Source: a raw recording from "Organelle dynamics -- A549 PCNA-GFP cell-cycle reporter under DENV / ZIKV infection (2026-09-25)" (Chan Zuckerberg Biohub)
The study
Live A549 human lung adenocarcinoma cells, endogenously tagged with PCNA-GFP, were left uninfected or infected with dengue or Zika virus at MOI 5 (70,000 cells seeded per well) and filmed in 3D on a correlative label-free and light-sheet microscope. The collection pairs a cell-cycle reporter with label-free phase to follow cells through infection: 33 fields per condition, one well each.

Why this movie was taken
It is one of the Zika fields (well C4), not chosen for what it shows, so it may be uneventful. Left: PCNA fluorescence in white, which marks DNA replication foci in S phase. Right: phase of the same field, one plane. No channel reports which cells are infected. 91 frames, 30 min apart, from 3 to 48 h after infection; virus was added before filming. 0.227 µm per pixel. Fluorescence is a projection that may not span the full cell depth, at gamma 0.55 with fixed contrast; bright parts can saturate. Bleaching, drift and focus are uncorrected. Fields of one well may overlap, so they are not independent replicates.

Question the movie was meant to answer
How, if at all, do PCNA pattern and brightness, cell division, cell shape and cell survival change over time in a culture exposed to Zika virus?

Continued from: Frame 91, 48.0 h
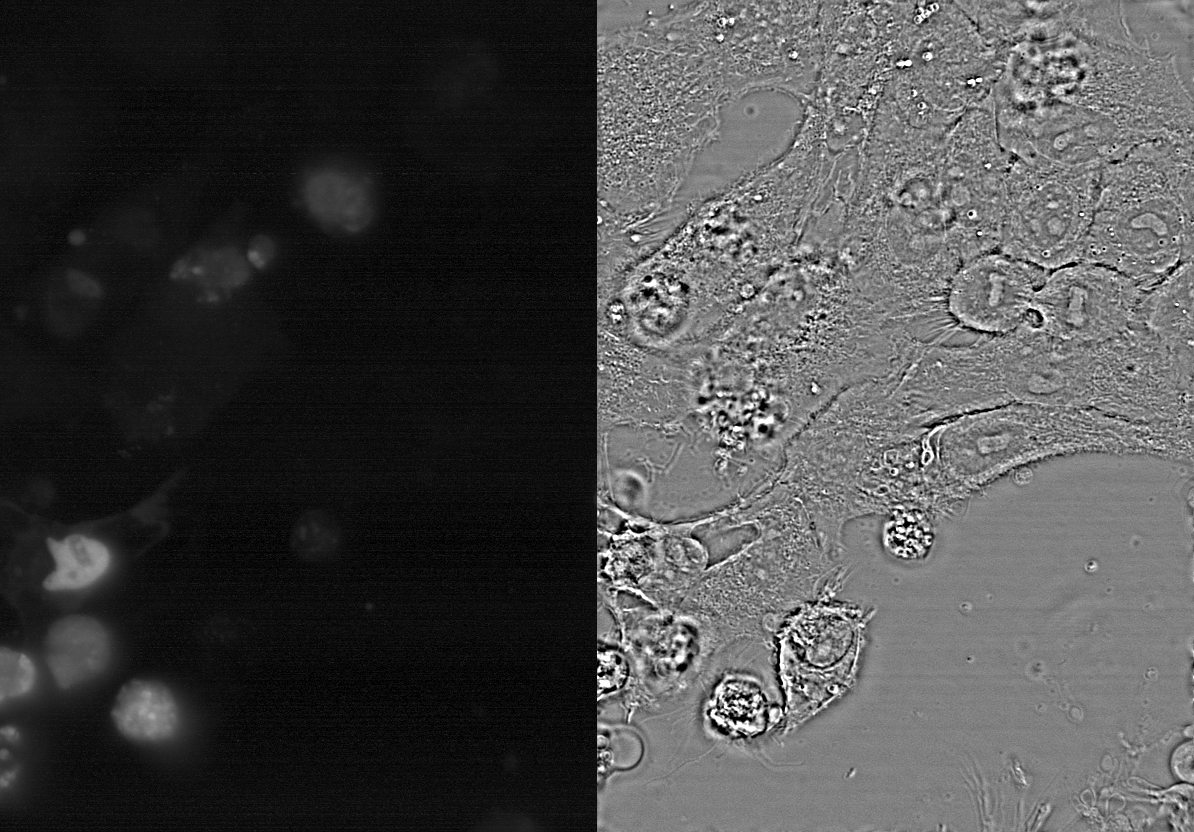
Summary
These A549 cells copy DNA using PCNA clamps, which form foci during S phase and disperse when replication ends. For about the first day they cycled. Three tagged nuclei were replicating at 3.0 h, and a fourth loaded clamps at 7.0 h. One S-phase cell finished by about 11 h, lost its nuclear boundary by 12.5 h and re-formed two nuclei by 13.5 h. The uppermost cell divided at 17–19 h. The middle cell replicated from about 7.0 to 22.5 h, entered mitosis by 25.0 h and left it abnormally at 28.0 h. Weakly tagged cells divided repeatedly, including a vesicle-laden one at 16.0–16.5 h.

The first probable apoptosis began near 24 h, and deaths accumulated from 28 h, first in weakly tagged cells. A replicating sister collapsed at 31.0 h, the middle cell at 34.5 h, one uppermost daughter from 33 h, and the replicating sister's smooth-PCNA sibling at 45.5 h. Meanwhile some corpses broke down or were probably engulfed. Much of the weakly tagged sheet stayed spread, and one cell divided at 47.5–48.0 h.

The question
The movie answers it partly. PCNA moved through normal S-phase patterns early (3.0 and 12.5 h; G2 and S nuclei at 24.0 h), but I saw no clear tagged S-phase nucleus after 30.5 h. With so few tagged cells, most of them dead, that does not show a replication block. Brightness cannot be interpreted, because bleaching is uncorrected and PCNA redistributes in mitosis and death. Division became sparse late but did not stop (23.5, 28.5, 30.0 and 48.0 h). Shape changes included reversible rounding, terminal blebbing and compaction (37.0 and 48.0 h), and granular, PCNA-poor regions beside the nuclei of three cells after mitosis. Zika clusters replication vesicles there in A549 cells (PMC13288479), but uninfected cells also have granular perinuclear areas. Dark perinuclear vesicles are not a viral sign, since an uninfected field also filled with them.

Survival fell late. Two other Zika fields of this well also accumulated many compact corpses from about 28 h, whereas three uninfected fields, filmed alike, gained almost none and still held replicating or dividing tagged cells near or after 40 h. That makes imaging stress alone an unlikely cause and favours infection, but each condition is one well and infected cells are not marked.

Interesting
1. The middle cell had an S phase of about 15.5 h, mitosis of at least 2.5 h, an exit with only one evident nucleus, then death 6.5 h later. Zika raises abnormal mitosis in neural progenitors (PMC5180086); replication stress carried into mitosis could link these events here, or they could be independent. The timing is fairly secure, but the cause is a guess from one cell. Compare many lineages with uninfected controls, adding chromatin and γH2AX labels.

2. Two probable sisters born near 13.5 h diverged: one replicated by 20.0 h and died at 31.0 h, while the other stayed smooth for about 32 h and died at 45.5 h. Inherited damage or p21 could hold one in G1. The divergence is clear, but sisterhood is only probable. A CDK2 activity sensor with p21 and viral-antigen staining would test this.

3. PCNA-positive granules overlay an intact, vesicle-laden neighbour from 38 h, suggesting that epithelial cells engulf corpses, a possible route for viral material. Confidence is moderate to low, since debris may lie on top. Membrane-labelled 3D imaging with a pH-sensitive corpse dye would separate these, and viral RNA staining would test transfer.

